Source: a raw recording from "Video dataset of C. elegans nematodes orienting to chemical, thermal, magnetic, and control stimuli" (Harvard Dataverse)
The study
The authors film groups of wild-type C. elegans in chemical, thermal or magnetic gradients and in controls, and track animal centroids to compare migration strategies.

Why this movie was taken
It is one of many recordings, a control for the chemotaxis and thermotaxis assays with no stimulus applied. Nominally 20-30 day-1 adult N2 worms are placed together in a droplet at the centre of a 10 cm square of agar; they can crawl away only once it is absorbed, at an unrecorded time. Single greyscale USB-microscope view, no fluorescent marker; worms are small bright curves. Only about the central 36 mm is seen (roughly 56 µm/pixel, inferred). 360 frames, 5 s apart, 0 to 29 min 55 s (inferred; no printed clock). Undulations are not resolved; worms merge when clumped and may leave or re-enter. Background subtraction and 70% dimming of static features also dim worms that stay put nearly throughout and leave dark halos around clumps. Fixed dark marks or crosses are plate features, reflections or pen marks of unknown meaning. Assays were randomly rotated.

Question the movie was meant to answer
Without an applied stimulus, whether, when and in which directions do the worms move from the centre, and how are they distributed over time?

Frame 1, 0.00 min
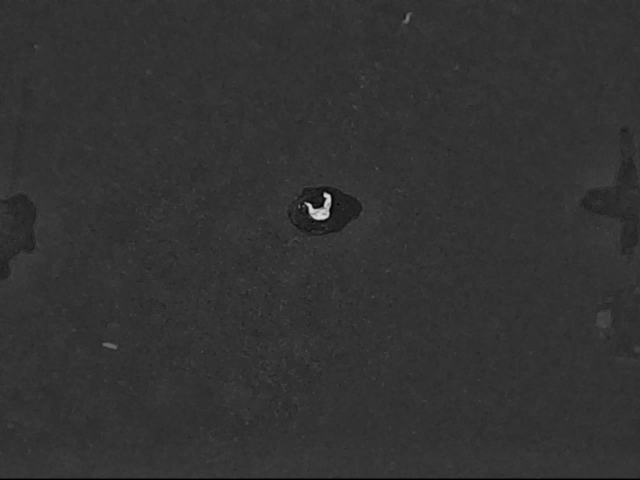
Young adult *C. elegans*, each about 1 mm long, are the system here, and at the start most of the group is probably still held in the central droplet. In general, a worm crawls by sending dorsoventral bends along its body: motor neurons contract the muscle on one side while inhibiting the other, and a thin water film presses the animal against the agar so that the bends give thrust. In deeper liquid it thrashes with little net travel, and surface tension at the drop's edge holds it in. Once free and without food, worms typically alternate forward runs with reversals and turns, first searching locally and later ranging farther. With no gradient applied, this control asks whether such intrinsic search spreads them evenly or whether a bias appears anyway.

The release site is a dark oval roughly 4 mm across, consistent with liquid not yet absorbed. The compact, bright U inside it may be worms packed together, but glare from the curved liquid surface could look similar, so I cannot count animals there. Two worm-sized bright curves lie well outside, on opposite sides of the drop; they are probably worms already on the agar, though one frame cannot show that they move. No outward dispersal from the drop can be judged yet.

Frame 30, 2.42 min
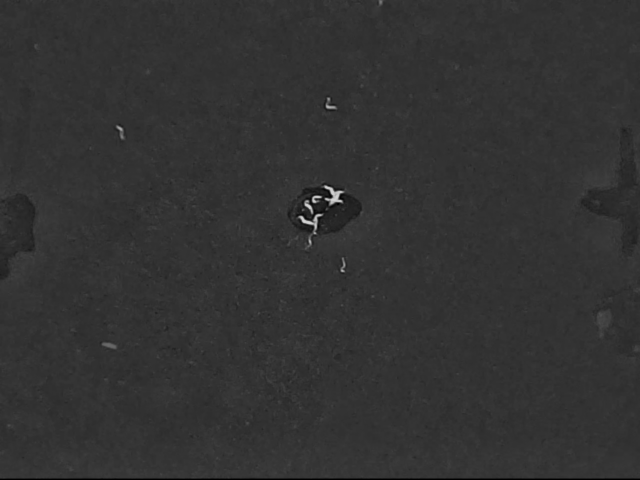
The worms are escaping the release site, probably because the liquid is soaking in and surface tension no longer holds them. The bright U keeps changing shape and now splits into branching groups, so it was largely a worm clump rather than glare. Those still together are probably stuck by a shrinking capillary film, which loosens as animals pull apart.

The first clear exit comes by 1.17 min from the blunt end of the oval. That worm runs about 11 mm in 50 s, roughly 0.2 mm/s, typical of sustained forward crawling off food. It then turns back inward. Later worms leave along both flanks; one of them runs about 9.6 mm in 45 s, also 0.2 mm/s, and is now at the margin. None has clearly left by the pointed end, but these few exits may reflect the drop's geometry rather than a preferred heading.

Of the two early outliers, one crawled away and the other never moved, so the latter is probably debris or an inactive worm.

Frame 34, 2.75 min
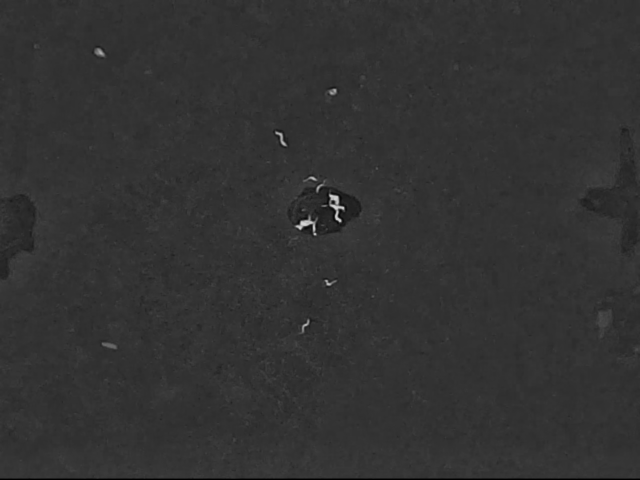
The droplet's hold is weakening further, and the freed worms differ in behaviour. From one long flank, one worm runs clear of the site, another skirts just outside the rim after appearing at the blunt end, and a third straddles the boundary. Most likely the liquid film is now thin enough at the edge for crawling thrust to overcome surface tension.

The worm that had just left by the opposite flank runs straight out, about 4.8 mm in 20 s (0.24 mm/s), as does the distant worm beyond the blunt end, until it slows and shortens. Two other free worms barely advance, about 1 mm each; one ends folded into a spot, the other in a V. These are probably deep reorienting bends, such as omega turns, within local search, though 5 s sampling hides the turn itself.

The remaining worms keep rejoining into two shifting clumps. Exits still favour the flanks, with none clearly from the pointed end, too few to call a bias.

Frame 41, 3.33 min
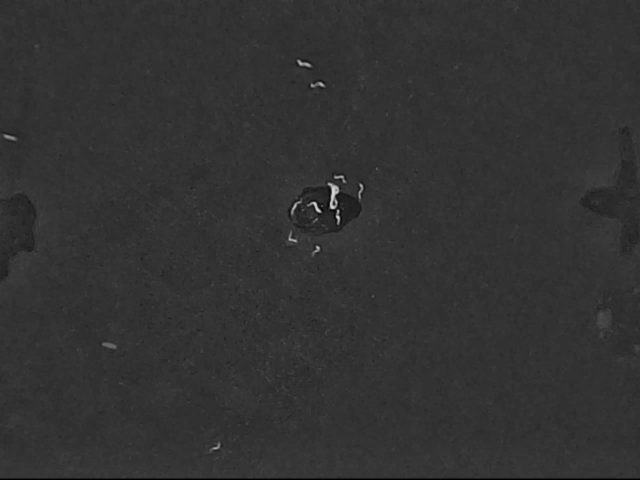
The blunt-end clump has come apart into separate worms, while the rest stay knotted mid-site. Individuals can now bend independently, probably because the film linking them is failing. The oval's outline hardly changes, and background subtraction may contribute to it, so it is a poor gauge of drying.

Freed worms show both parts of search. Three sustain runs of about 0.25 mm/s: one from the first flank exits the view, another down the opposite flank nears the margin, and the distant blunt-end worm, after shortening, heads off anew and reaches the side edge, supporting a reorientation there.

Others come back. A worm enters from the edge and curves aside, the V-shaped worm creeps back toward the site, and another heads inward to beside the pointed end. Such returns fit local search off food, though lingering moisture or worm cues could contribute.

One worm does cross the pointed end: it straddles the rim at 2.92 min, lies wholly outside at 3.00 min, then turns along the rim and is probably back inside by 3.17 min. That side can therefore be crossed, although this exit does not last. No heading bias is established.

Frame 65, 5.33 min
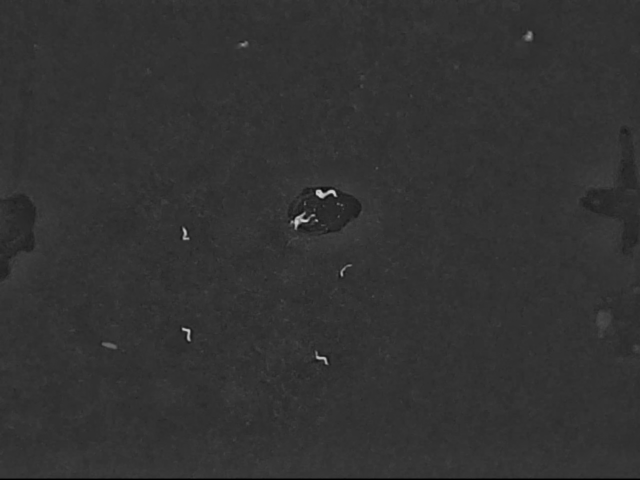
The release site is now leaking worms one by one while still holding a core group. About five worms lie separately inside early on, but by 4.33 min most are knotted along one flank, and two clumps remain now. Separation was therefore temporary, and my earlier reading of a failing film was premature: residual capillary attraction or simple collisions probably keep regrouping them.

Among free worms, one runs outward for over a minute at about 0.2 mm/s, slowing before it stalls as a compact spot. Another stays within about 1 mm for some 25 s, drawing up into a round spot twice with a brief stretch between, then moves off. Both shapes suggest tight coils or pauses during reorientation.

Headings stay mixed. Others probably curve around the blunt end, skirt the pointed end from outside, or return inward from the far margin at about 0.2 mm/s. One straddling the blunt-end rim probably rejoined a clump. Turning thus redirects dispersal without an applied stimulus, though these few tracks cannot exclude a bias.

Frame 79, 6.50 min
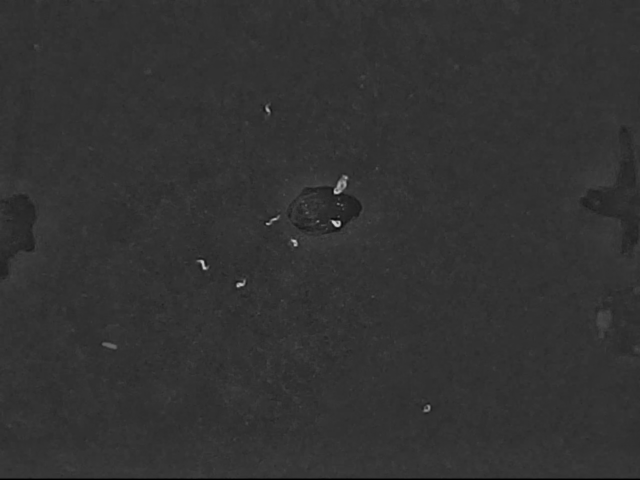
The release site is nearly empty. Its core group separates briefly into crawling individuals by 6.08 min, then most regather into a ring-shaped knot that crosses the flank and now lies largely outside the oval. A knot that persists beyond the site suggests the worms are held more by carried liquid between their bodies than by the droplet. Social attraction is less likely, since N2 usually aggregate weakly. Other worms leave past the blunt end, and one compact worm or small clump remains inside.

Freed worms continue to reverse course. One nears the margin, then comes back toward the site. Beyond the blunt end, two double back, and a third, approaching from one flank, probably reaches the worms at the rim. Another runs at about 0.2 mm/s, then stays put and coils into a small ring, probably during reorientation. One more disappears at the far margin. Local search thus keeps most visible worms near release, with no established bias.

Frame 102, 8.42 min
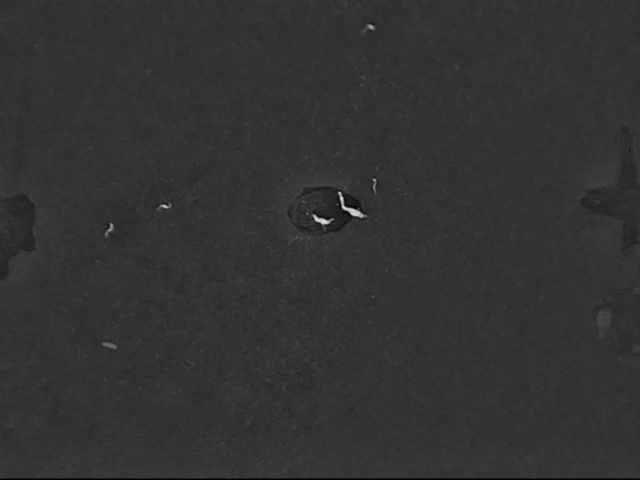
The release site is refilling, so its near-emptiness was temporary. The ring-shaped knot beyond the flank loosens by 6.83 min and its last worms draw back across the rim, while worms near the blunt end probably rejoin the site. At 7.50 min about five lie separately inside, then link into a chain and end as two clumps. A knot that loosens outside while groups re-form inside weakens my carried-liquid explanation; residual moisture at the site or collisions now fit better, and traces of food or worm cues remain possible.

Search loops feed this return. One worm runs from the flank around the pointed end and back toward the opposite flank, at about 0.2 mm/s throughout. The ring-coiled worm straightens, creeps, then runs to the margin and is lost from view, supporting a pause or reorientation. Another slowly works free at the pointed end, the first exit there that lasts, so the earlier flank preference was probably not absolute. Two worms still wander beyond the blunt end.

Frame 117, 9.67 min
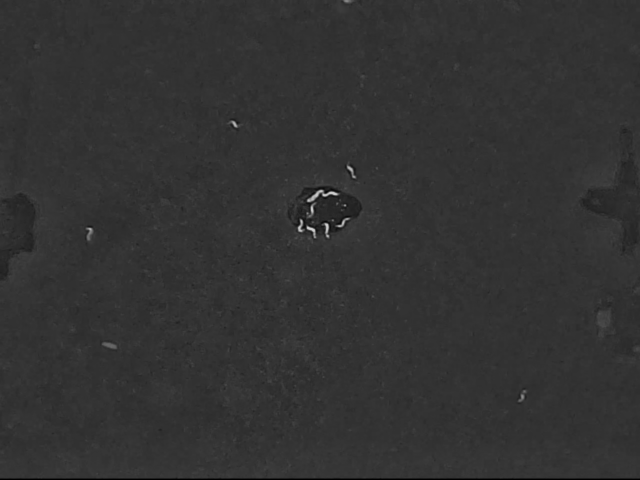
The worms at the release site are now mostly separate, yet few leave, so clumping alone no longer explains why they stay. The chain across the pointed end breaks by 8.67 min and several worms emerge there, further weakening the idea that worms prefer to leave by the flanks. Most of these probably drift back. Inside, knots form and loosen within tens of seconds, ending with at least seven worms, mostly along the rim and several straddling it. Worms reaching out over either flank also seem to come back in. The rim probably redirects crawlers through residual surface tension or a change in agar texture, although worm cues or food traces could also hold them.

Outside, search remains looping. A worm that probably left by the pointed end swings round and heads back at roughly 0.2 mm/s. Beyond the blunt end, two worms double back, one pausing in a tight bend before setting off again. Another enters from the margin, then turns repeatedly nearby. These reversals show no shared heading.

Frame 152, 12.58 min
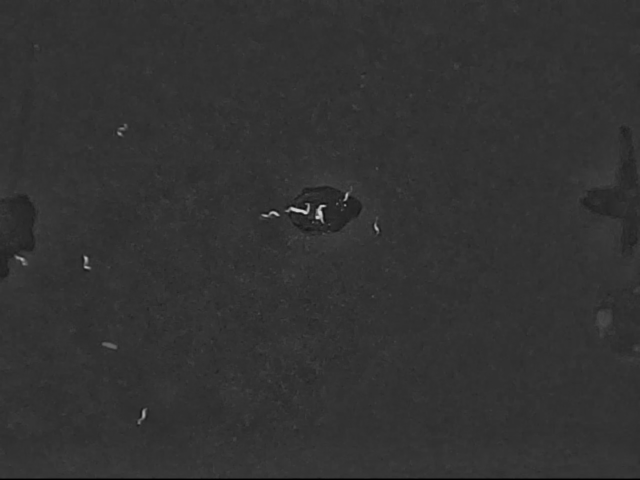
The release site still holds a changing group, and contact with other worms does not seem to be what holds it. What is probably a crossing pair outside one flank at 10.17 min is about 3 mm apart 30 s later, whereas inside, worms pack into two compact knots, loosen into branching chains and regroup. This favours residual moisture or another local feature of the site over social attraction; food traces or worm cues remain possible. Worms now straddle or sit just outside the blunt end, one flank and the pointed end, so exit is possible in several directions.

Free worms are becoming unevenly spread. One far worm beyond the pointed end advances little, compacts, probably while reorienting, and is gone by 11.58 min. From then on, nearly all distant worms lie toward the blunt end. My earlier view of mixed headings needs this qualification, but worms leaving view, re-entry and small numbers could produce the imbalance without any directional cue.

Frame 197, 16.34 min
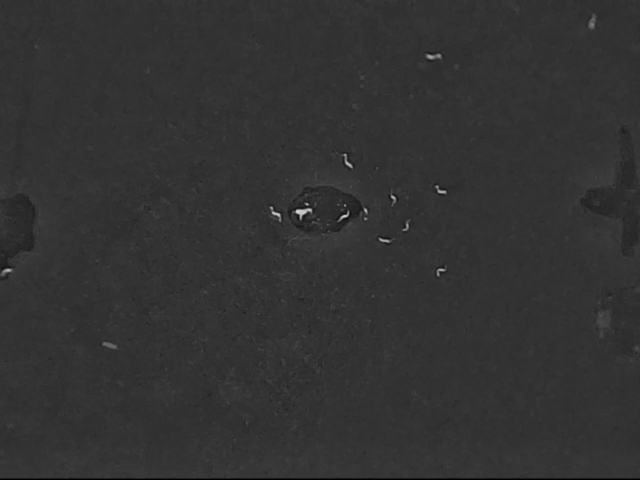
The worms' uneven spread has reversed, so the blunt-end imbalance I noted was temporary. By 13.83 min the outlying worms there have moved on or left view, and by 16.34 min most free worms lie beyond the pointed end, about half a dozen within roughly 7 mm of it, with only one at the far blunt-side margin. A fixed directional cue should not switch sides like this; individual search, uneven release and traffic across the edge of view explain it better.

The release site probably feeds the new cluster. A worm straddles the pointed end at 14.50 min, two lie just beyond it at 15.09 min, and more follow, while the resident groups shrink to one small clump and a single worm. Some may instead be returning, since identities are uncertain between sightings.

Contacts outside remain brief: three worms gathered beyond one flank at 14.50 min have scattered by 15.09 min, and a touching pair past the blunt end at 15.67 min is later gone. This again argues against strong social attraction.

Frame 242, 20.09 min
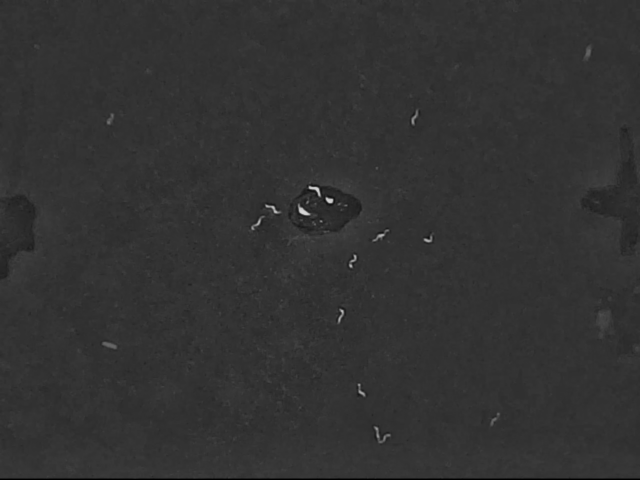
The pointed-end cluster has dissolved and the worms have redistributed once more, as intrinsic search would predict. By 17.59 min they are spread, with several far out beyond one flank and others close to the opposite rim. By 20.09 min the largest share of free worms, about five of twelve, lies beyond that second flank, out to about 14 mm. A third shift in the crowded side argues further against a constant cue, though contacts and edge traffic hide some identities.

The release site is partly refilled: by 18.84 min three or so worms join the clump inside, two crossing near the pointed end, and two compact groups remain. The blunt-end clump holds nearly the same crescent shape from 18.17 min, suggesting residual liquid or inactivity locally; glare could contribute.

Two free worms have largely stopped searching. One far out advances about 2 mm, halts by 16.6 min and then stays within about 0.5 mm to the end of this interval. Another rests near the site from about 17.3 min, still there now although passing worms touch it. Neither needed a clump to stop, and stops of three minutes or more far outlast a reorienting coil. They are probably bouts of quiescence or extreme dwelling, though a weakened worm would look similar. In liquid, wild-type worms alternate swimming with quiescence lasting several minutes (PMC2834598); whether these stops on agar are related is a guess.

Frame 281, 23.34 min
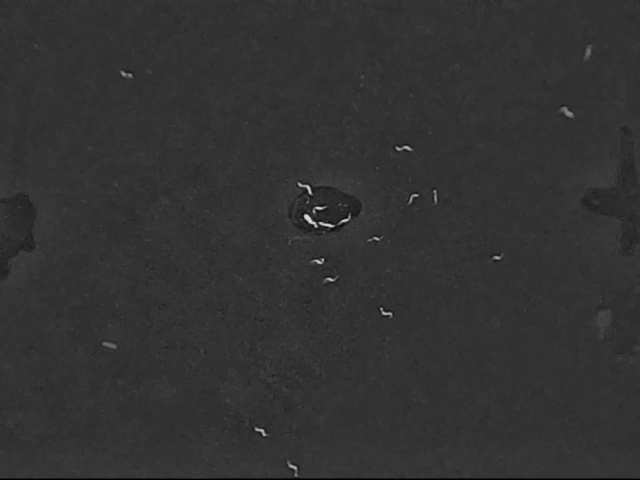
The release site empties almost completely and then partly refills, so worms still pass freely in both directions across its rim. By 20.67 min the second compact group has given way to separate worms strung across the site. More then lie around the rim, and by 22.84 min only one branched clump remains, reaching the second flank. At 23.34 min it has resolved into a chain along that rim, with one worm inside and another straddling the first flank.

The blunt-end crescent barely changes until 22.25 min, then joins the branching group and shifts, so it was at least partly worms rather than just glare, probably inactive or held by local moisture.

Free worms occupy both flanks and the blunt end at 21.17 min, but by 23.34 min they mostly fan from beyond the pointed end to the second flank. This changing imbalance, with touching pairs again short-lived, fits individual search, though edge traffic hides identities.

The two resting worms do not travel during the whole interval. The far one has now spent more than six minutes in one place, and the one near the site about six, keeping its place through repeated contacts. Their arrest is therefore a lasting state rather than a turn, and touch from a neighbour does not reliably end it. Another distant worm, by contrast, pauses, relocates several millimetres, then slows again.

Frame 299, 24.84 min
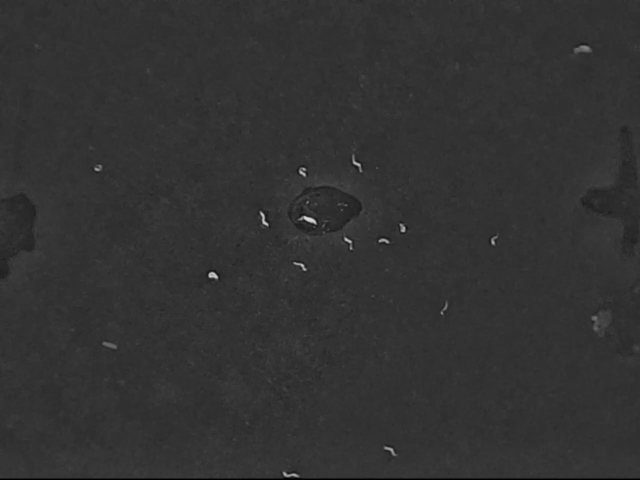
The release site has nearly emptied again, and crawlers now pass straight through it. The chain along the second flank is gone by 23.84 min. From 24.17 min one worm crosses from the second flank to beyond the first, turns there, and crosses back to leave by the second flank by 24.84. Another crosses the opposite way between 24.42 and 24.75 min, about 4.5 mm at 0.2 mm/s, then curls just outside the first flank. Passage at ordinary crawling speed suggests that little surface tension now holds worms at the rim. The blunt-end clump stays, but it is not rigid: compact at 24.09 min, it puts out a bent, worm-like end by 24.25 and settles into a short oblique body, so it holds at least one living worm.

Free worms surround the site more evenly, weakening the second-flank imbalance. One probable track runs from near the second flank for about 12 mm in a minute (0.2 mm/s), and another reaches the pointed-side margin at 0.25 mm/s. Four worms lined up beyond the pointed end at 24.09 min soon spread apart; one was the worm already resting there, so this was probably chance crossing rather than following.

Two worms beyond the blunt end also compact, probably while reorienting. The resting far worm coils at 24.34 min and has reopened by 24.84, so it is alive after more than seven minutes in one place.

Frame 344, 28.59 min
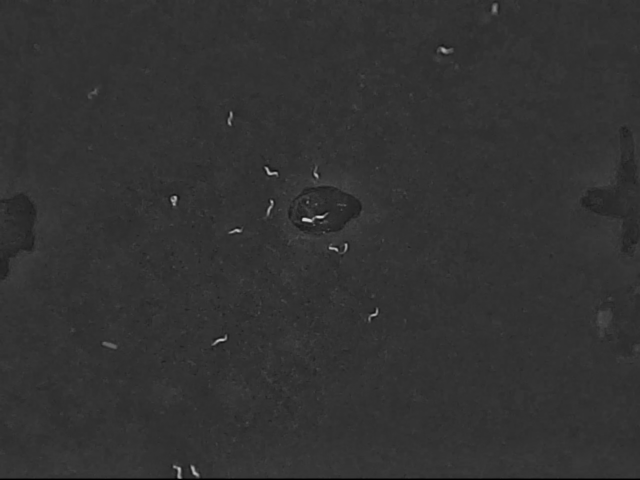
The release site now works more as a thoroughfare than a trap. Visitors lie against the blunt-end clump at 25.50 min, cross near the pointed end at 26.09, straddle the first flank at 26.67 and form a chain across the second flank at 27.34. By 28.00 min only the compact remnant is inside, and a worm is touching it again at 28.59. These brief stays agree with the free crossings seen just before, so the holding by moisture I proposed earlier probably no longer applies to newcomers. The clump has shrunk by 25.75 min to about one short body length, roughly 0.7 mm, and stays put, probably an inactive worm or two, perhaps with some glare.

Search still brings worms back: at 26.67 min about ten lie near the rim, but by 28.59 they have spread, mostly toward the blunt end and both flanks, leaving the area straight beyond the pointed end empty. That imbalance has shifted again, supporting individual wandering over a fixed heading.

Both long-resting worms move at last. The far one sets off by 24.92 min, after about eight minutes, travels about 5 mm in a minute, roughly half the usual running speed, then stops again at the margin for over two minutes. The one near the site creeps about 1 mm and probably leaves between 26.2 and 27.1 min, after about nine. Their arrest was therefore reversible, as in dwelling or quiescence, rather than death.

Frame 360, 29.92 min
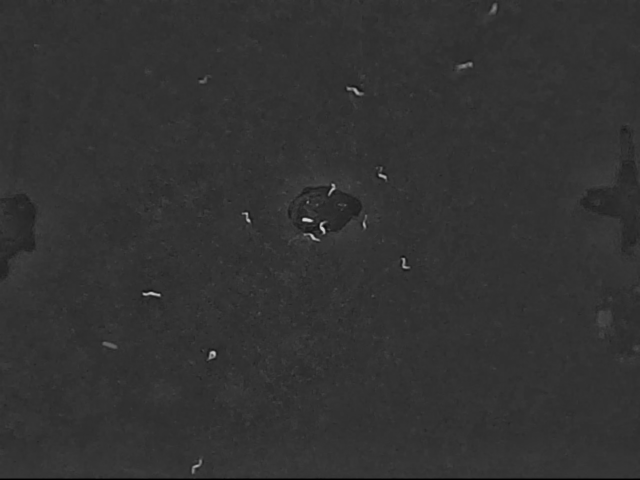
The worms still revisit the release site at the end, but they neither stay nor clump for long. A chain of worms crosses the blunt end at 29.00 min, and about six crowd beside the compact remnant at 29.25. By 29.50 they have largely separated, which fits converging search loops better than capillary trapping, though food traces or worm cues could still draw them back. The remnant keeps its rod shape as visitors come and go, so it is inactive, or partly glare.

Run and dwell coexist. One worm enters from the pointed-side margin and runs about 10 mm in 65 s (0.15 mm/s), another arcs around far beyond the blunt end, and one coils and reopens within about 1 mm. The worm that stopped at the margin stays there throughout, four minutes in place by the end. Locomotor state, not only turning, thus limits dispersal.

About thirteen moving worms remain in view, several again around the pointed end. The crowded side keeps changing and no lasting heading emerges, as expected of unstimulated search. Worms beyond view, probably many of the nominal 20–30, leave a weak bias untested.

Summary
Young adult worms left a drying droplet and searched bare agar by alternating runs, turns and pauses. At 0.00 min most were probably packed in the central clump. The first clear exit came by 1.17 min, and other worms followed singly while the core group repeatedly knotted and separated. Early on, capillary forces probably held worms together and surface tension kept them at the rim. By 9.67 min the resident worms were mostly separate and several straddled the rim; by about 24.5 min worms crossed the site at ordinary crawling speed.

Sustained runs reached about 0.2–0.25 mm/s, typical of crawling off food. Compact coils, probable reorientations, reversals and long stops counteracted these runs, so worms kept returning. One worm stayed in one place for about eight minutes and another for about nine before each moved again. About six worms were outside the site at 5.33 min and about thirteen at 23.34 min. The crowded side changed repeatedly. Late visits to the site were brief, and at 29.92 min about thirteen moving worms were scattered widely, with one motionless at the margin and one compact, inactive remnant at the site.

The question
The movie answers this partly. Unstimulated worms do leave the centre: the first clear exit comes by 1.17 min, and release continues gradually. Return traffic is heavy, with roughly two inward crossings for every three outward ones about 5–6 mm from the centre. Early exits used the flanks and blunt end; the pointed end was crossed briefly at 3.00 min, and the first lasting exit there came by 8.42 min. Free worms were concentrated toward the blunt end around 12 min and the pointed end at 16.34 min, and the largest share lay beyond a flank at 20.09 min. By 29.92 min they lay on all sides, several near the site. The typical distance of visible free worms did not grow: its median was about 10 mm between 5 and 15 min and 7 mm afterwards, although worms that go farther are lost from view. These shifts argue against a strong, constant heading shared by the group. They do not show that each worm wanders without direction: in earlier work single unstimulated worms often kept a direction for tens of minutes, yet the group showed no common bias (PMC3818405). A weak bias remains untested, because worms leave the 36 mm view, identities are lost and droplet absorption was not recorded.

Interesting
1. Worms repeatedly revisited the release site, even late (about six beside the remnant at 29.25 min). Local search is reported to give way to wider search after about 15 min off food (PMC4358340), but these late returns show no obvious switch among the worms in view. Looping search may explain them, or food traces or worm cues may attract the animals. The revisits are clear, but attraction is uncertain. Tracking identified worms around washed, conditioned and sham droplet spots would test it against simulated search.

2. Two isolated worms stopped for about eight and nine minutes (from 16.6 and 17.3 min), one despite repeated contacts, and then moved; one stopped again at the margin from 25.9 min to the end. This could mean quiescence or extreme dwelling, which would limit dispersal independently of turning. I am confident that they stopped and were alive, but not of the state; fatigue or injury from handling could look the same. High-resolution posture and pharyngeal pumping recordings, with a gentle touch to test arousal, could separate these states.

3. Knots formed repeatedly at the site, whereas contacts outside were mostly brief. Local moisture is a plausible cause, with moderate confidence; free crossing of the site late on fits its drying, but the ring-shaped knot outside the rim at 6.50 min complicates it. Varying droplet volume and drying time, and comparing N2 with *npr-1* mutants, would separate capillarity from social behaviour.

